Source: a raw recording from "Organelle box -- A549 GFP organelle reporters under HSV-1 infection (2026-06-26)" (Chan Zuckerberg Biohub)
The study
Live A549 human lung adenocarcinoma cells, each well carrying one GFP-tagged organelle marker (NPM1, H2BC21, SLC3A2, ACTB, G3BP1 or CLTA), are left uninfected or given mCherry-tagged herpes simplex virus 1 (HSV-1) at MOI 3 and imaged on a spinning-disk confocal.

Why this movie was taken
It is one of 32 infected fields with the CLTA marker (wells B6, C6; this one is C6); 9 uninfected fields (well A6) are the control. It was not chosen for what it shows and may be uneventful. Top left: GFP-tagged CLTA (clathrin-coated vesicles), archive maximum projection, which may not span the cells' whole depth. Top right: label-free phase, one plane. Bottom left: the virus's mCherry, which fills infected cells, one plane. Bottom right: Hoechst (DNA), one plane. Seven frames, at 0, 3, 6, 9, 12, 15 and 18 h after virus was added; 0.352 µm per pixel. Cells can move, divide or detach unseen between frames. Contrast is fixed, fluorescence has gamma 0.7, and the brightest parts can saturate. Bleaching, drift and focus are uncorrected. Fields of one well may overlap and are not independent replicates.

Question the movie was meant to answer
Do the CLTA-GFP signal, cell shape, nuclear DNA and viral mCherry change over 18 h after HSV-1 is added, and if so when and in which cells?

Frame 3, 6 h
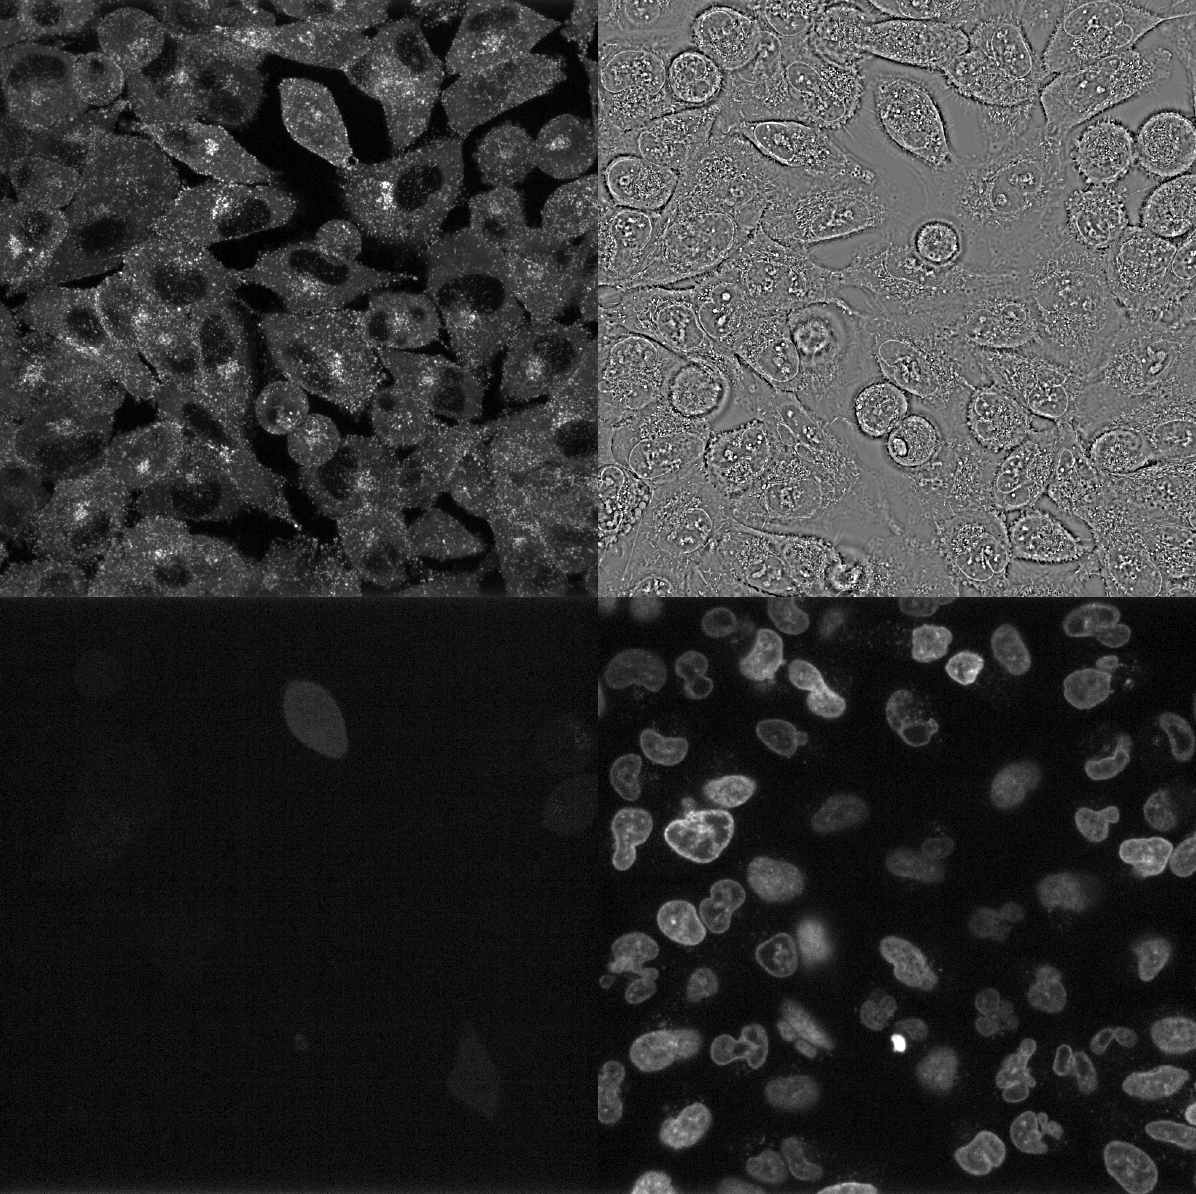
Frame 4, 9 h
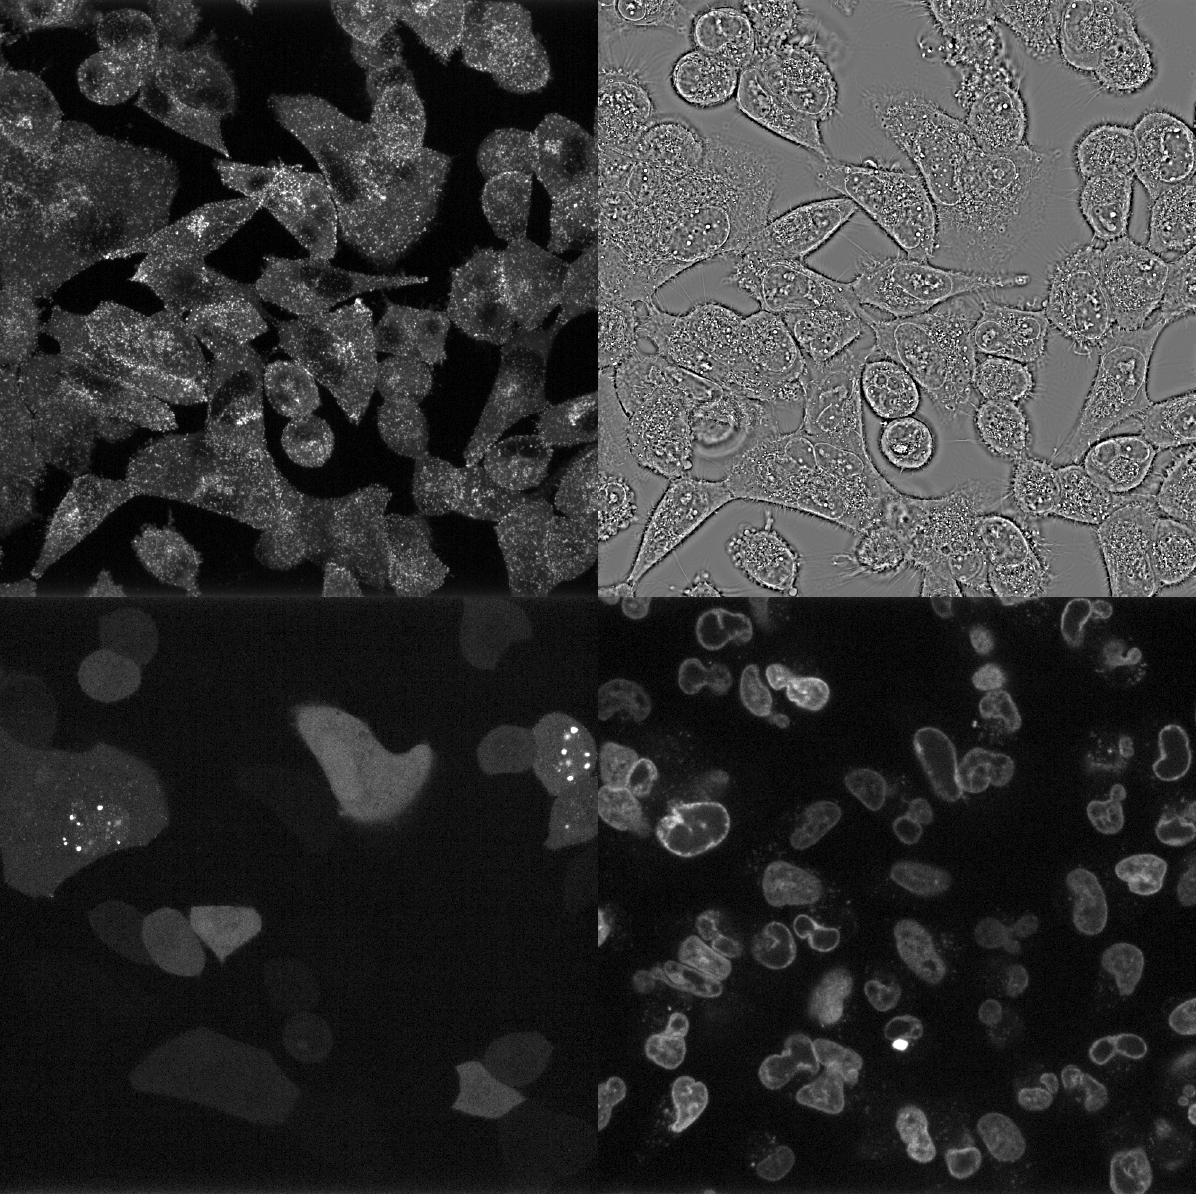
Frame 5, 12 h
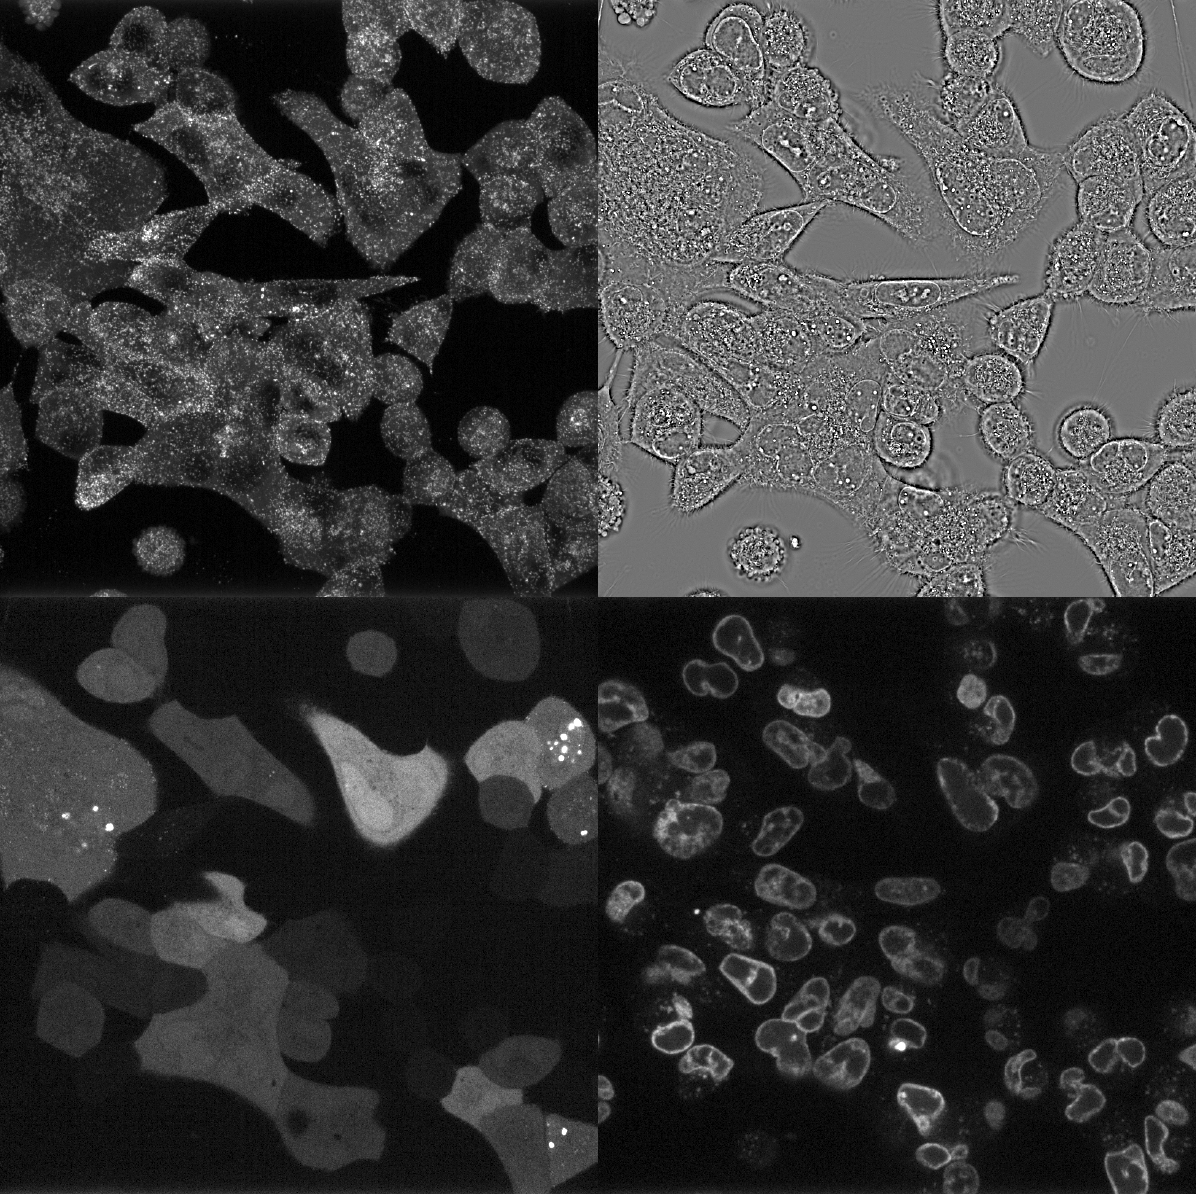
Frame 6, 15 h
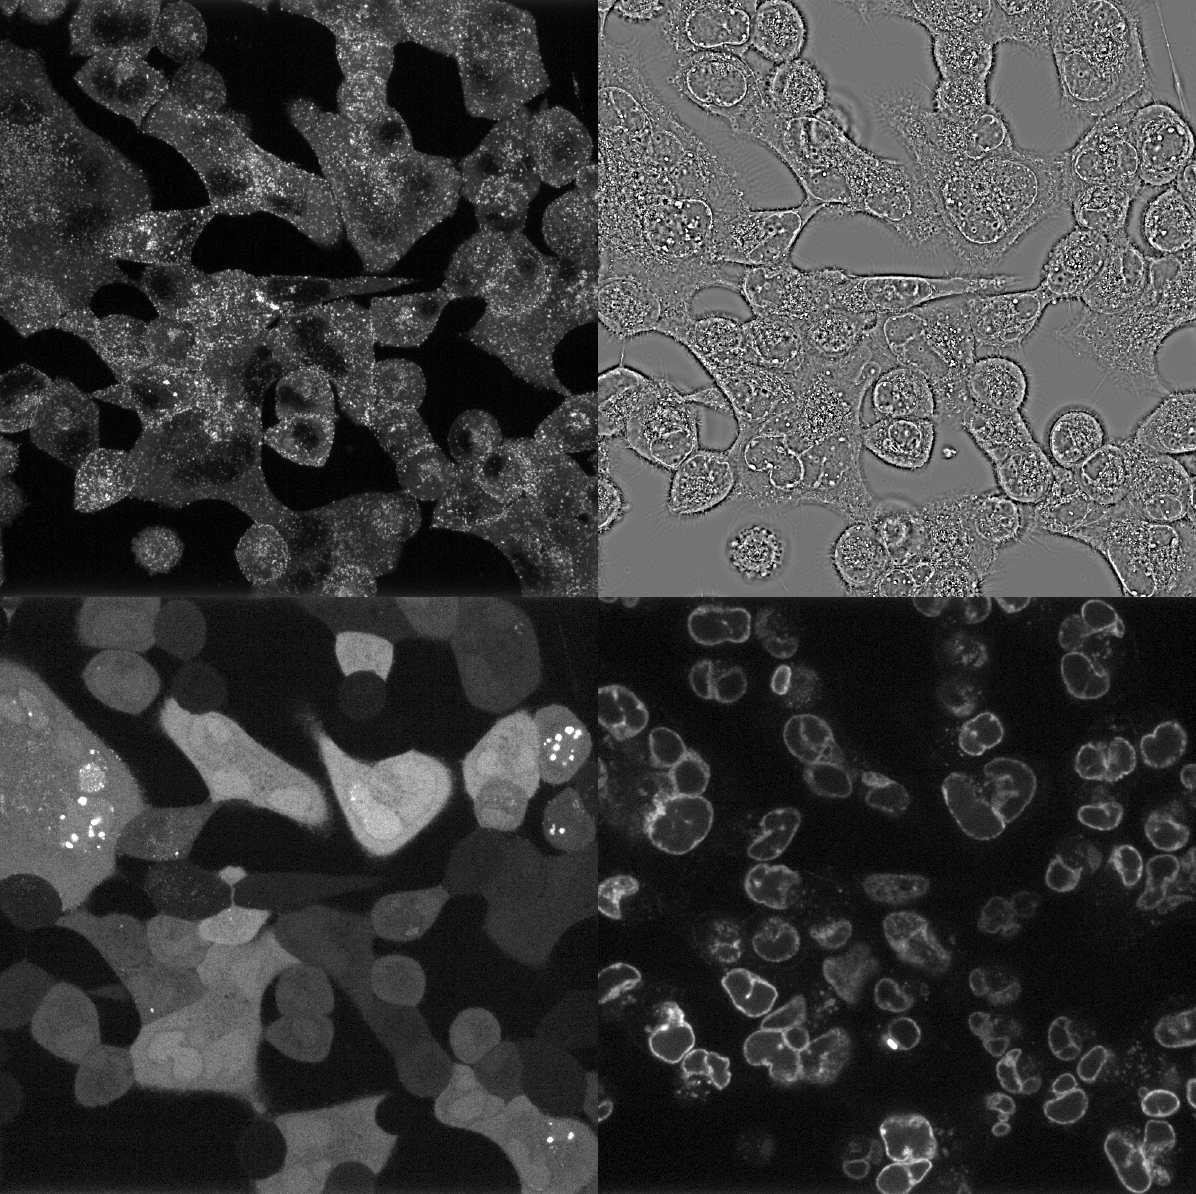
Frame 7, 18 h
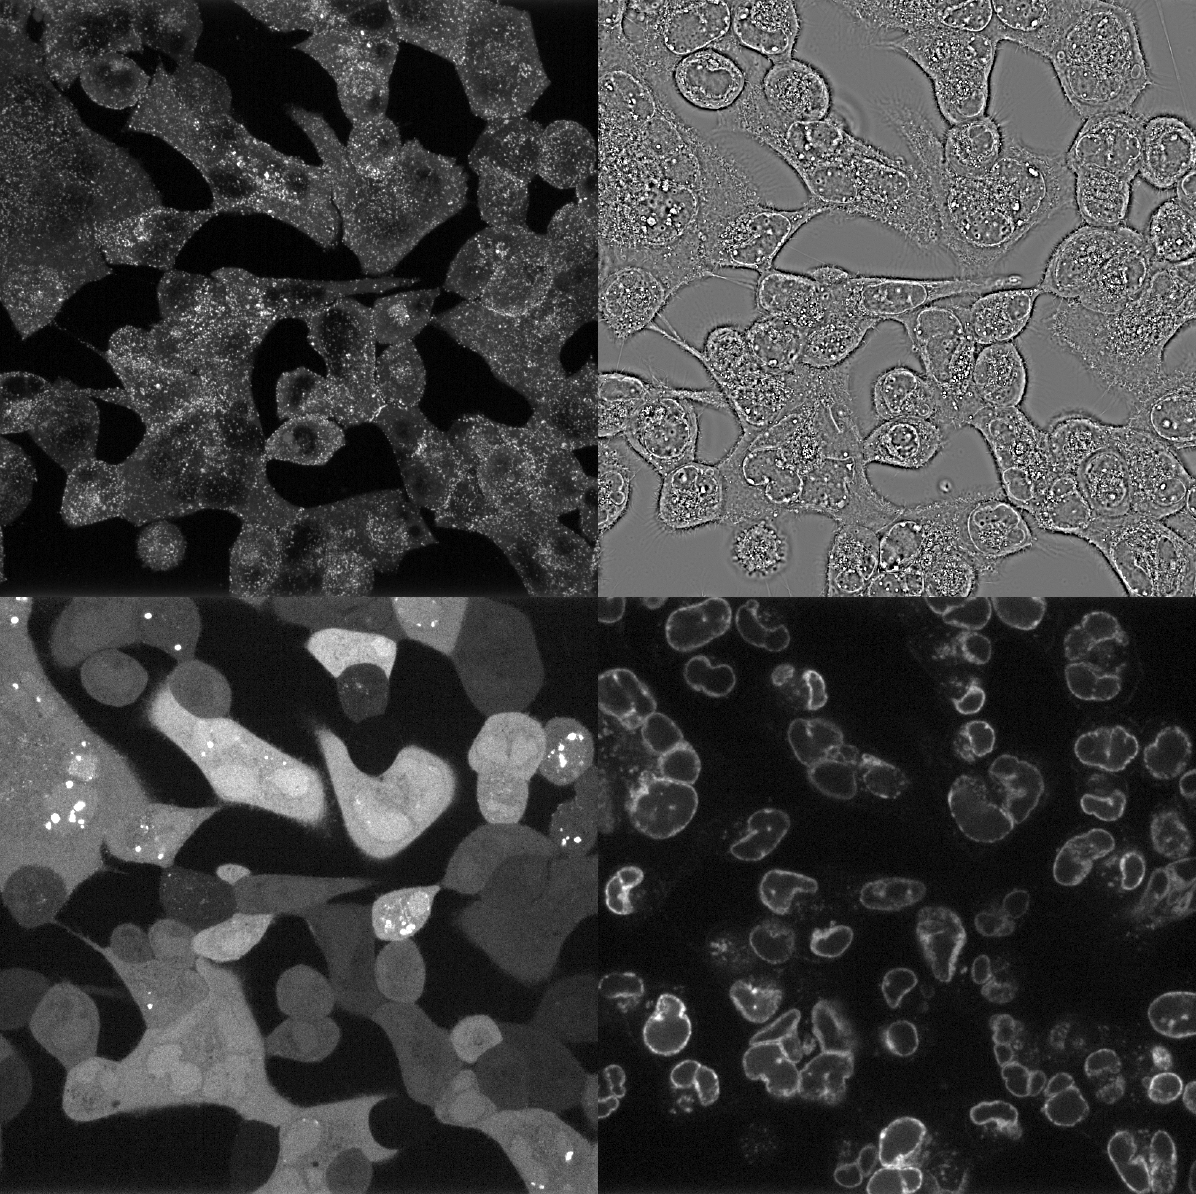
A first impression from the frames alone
Neighbours reach equal mCherry while their clathrin-puncta densities stay different: possible fusion in which soluble protein mixes before organelles. Seen: between 15 and 18 h the mCherry step at both borders almost disappears. CLTA-GFP puncta remain denser in the smaller partner, and the rounded cell keeps a phase edge. Established: HSV-1 glycoproteins can fuse cells, and soluble protein diffuses faster than membrane organelles. Inference: narrow fusion openings may pass cytosol while holding back endosomes and coated membranes. Independent rises in expression or overlap in z could look the same, and 3 h sampling is far slower than diffusion.

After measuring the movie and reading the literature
Some infected neighbours probably fuse; organelle hold-back unproven
Between 15 and 18 hours, 5 of 34 tracked pairs of touching herpes-infected lung cells lost most of the step in red viral reporter between them, probably because they fused, but the clathrin spots left denser in some of the smaller cells do not show that a narrow opening held organelles back.

The decisive tests, bleaching one partner and a membrane dye with minute-scale stacks, cannot be run on frames 3 h apart. What follows is inference from brightness and shape.

At 15 h two small infected cells each met a larger, brighter one across a twofold mCherry step. By 18 h the angular cell and the flat cell were level (34 v 33, from 14 v 27), with no residual edge and even values away from the nucleus [16, 19, 37]. The rounded cell and the multinucleate sheet came close at the border (33 v 36, from 16 v 30), but deeper in the rounded cell mCherry remained 27-30, against about 36 in the sheet [16, 37]. Crowding by organelles may explain that gap; so may incomplete equality. Both borders changed as reported, the first more convincingly.

To give a denominator I tracked 42 touching pairs in four infected fields. Of 34 with a clear step at 15 h, 6 matched at 18 h; inspection removed 2, and the rounded cell joins on its border profile, making 5 of 34 [35, 37]. They lie in 3 of 4 fields. Most neighbours, 29 of 34, did not qualify.

Fusion is the best explanation, about 80% for the first pair and 65% for the second. A multinucleate sheet is present [7] and no continuous membrane line crosses either body [29]. Against it, the brighter partners did not dim, the small cells' gains are ordinary, separate equal cells show barely visible lines, and 3 of 4 pairs matched at 15 h had diverged by 18 h [16, 29, 35].

The claim that clathrin membranes are held back is not supported. The contrast existed before mixing in both pairs [16, 19]. Border measurements hold it roughly steady or raise it, while interior boxes show it falling (3.3 to 2.2 and 3.0 to 1.9), so slow mixing is possible [16, 19]. Spot counts in the small cells (12-15 per 100 um2) match the perinuclear zones of their own partners (14-15) and exceed only the thin lamella (8-10) [19]. GFP is a maximum projection, so a thick cell collects more spots per area, while mCherry is one slice; that mismatch alone can produce even mCherry beside unequal GFP. One C_6_14 pair, equal in mCherry, twofold different in GFP and partly cleft, is the only good lead [24, 29].

The nearest paper I opened shows pseudorabies pores passing small dye before 40 kDa dextran, then syncytia [33]. Soluble protein also passes from HSV-1-infected cells into axons [34]. The record has no paper and does not discuss fusion [2]. What is left as new is the clathrin view of a few A549 pairs, in two wells, found after few searches.

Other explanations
1. Independent expression reaching the same level (A about 12%, B about 25%). For: 6.5% of random cell pairs agree within 8%, 3% within 4% [19]; of 4 pairs matched at 15 h (below 1.15), 3 had diverged to at least 1.4 at 18 h, so a match at one time is not fusion [35] (one of those 3 may be inflated by a nucleus). Against: A shows no residual edge and even levels. Chance was not modelled for tracked pairs, so 5 of 34 is not a significance test.
2. Overlap in z (A about 5%, B about 7%). For: A's border is oblique; B keeps a phase edge [12]; mCherry is a single plane. Against: in A the level is even throughout, far from the border [37].
3. Narrow opening that sieves organelles (about 7%). For: low-percentile GFP stays unequal in A (11.9 v 8.1) and C_6_14 (9.2 v 3.0) [16, 29]; C_6_14 keeps a cleft [24]. Against: no opening is resolved; puncta contrast predates mixing in A, B and C_6_14; interior-box contrast falls rather than holds [19]; B_6_1 redistributed its puncta; the third main pair showed equal GFP points before and after (14:14, 14:15) [35].
4. Focus, bleaching or saturation (under 3%). Other borders stay sharp [19]; saturated pixels are few [12].

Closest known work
- Nearest: PMC2763221 (passages opened [33]). Pseudorabies virus in neurons: gB-dependent pores pass small dye first, 40 kDa dextran by 24 h, syncytia by 40 h. Same: alphaherpesvirus fusion with graded content mixing. Differs: neurons, injected dyes, no organelle marker.
- PMC4431828 (passages opened [31, 34]): soluble fluorescent protein passes in bulk from VZV- and HSV-1-infected cells to axons; FRAP supports diffusion. Differs: cell-to-axon, no clathrin.
- PMC2646142 (passages opened [22]): reovirus FAST proteins; stable pores (calcein transfer) separable from later expansion to syncytia. Differs: virus, no organelle readout.
- PMC5962101 (passages opened [23]): fusion is rare in HSV-1 infection unless syncytial mutations or salubrinal. Differs: Vero cells, fixed ZO-1/DAPI scoring.
- PMC13556964 (passages opened [30]): review of syncytium-forming HSV-1, small then large pores; no organelle-mixing data in the passages read.
Left as new: only the side-by-side view of viral soluble mCherry and CLTA-GFP in A549 pairs. No new mechanism.

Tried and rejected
- Dilution of the brighter partner: not seen, and not decisive.
- Fold-rise as an outlier test: failed; small cells are inside the range [16].
- Dark membrane line (ridge and dip): absent as a continuous line, but weak [24, 29].
- GFP 20th percentile as soluble-clathrin mixing: inconclusive (puncta blur, maximum projection); unequal in A, equal before and after in B [16].
- My first claim that GFP contrast is unchanged: withdrawn. Border flanks hold or rise, interior boxes fall. From 15 to 18 h the small cells fell 18% and 29% [19], against 6% for the whole field [36].
- My first claim that puncta asymmetry predates mixing in every pair: withdrawn. In B_6_1 it was 17.1 v 15.7 before and 23.8 v 13.3 after, in a reoriented body [24].
- Census hits rejected by eye: B_6_1 bright cell (misplaced point) and B_6_15 pair (edge kept) [35, 37].
- Null windows crossing the cell edge were discarded [19, 29].
- Borders and points were placed by hand, without blinding; some cell matches between 15 and 18 h are uncertain.

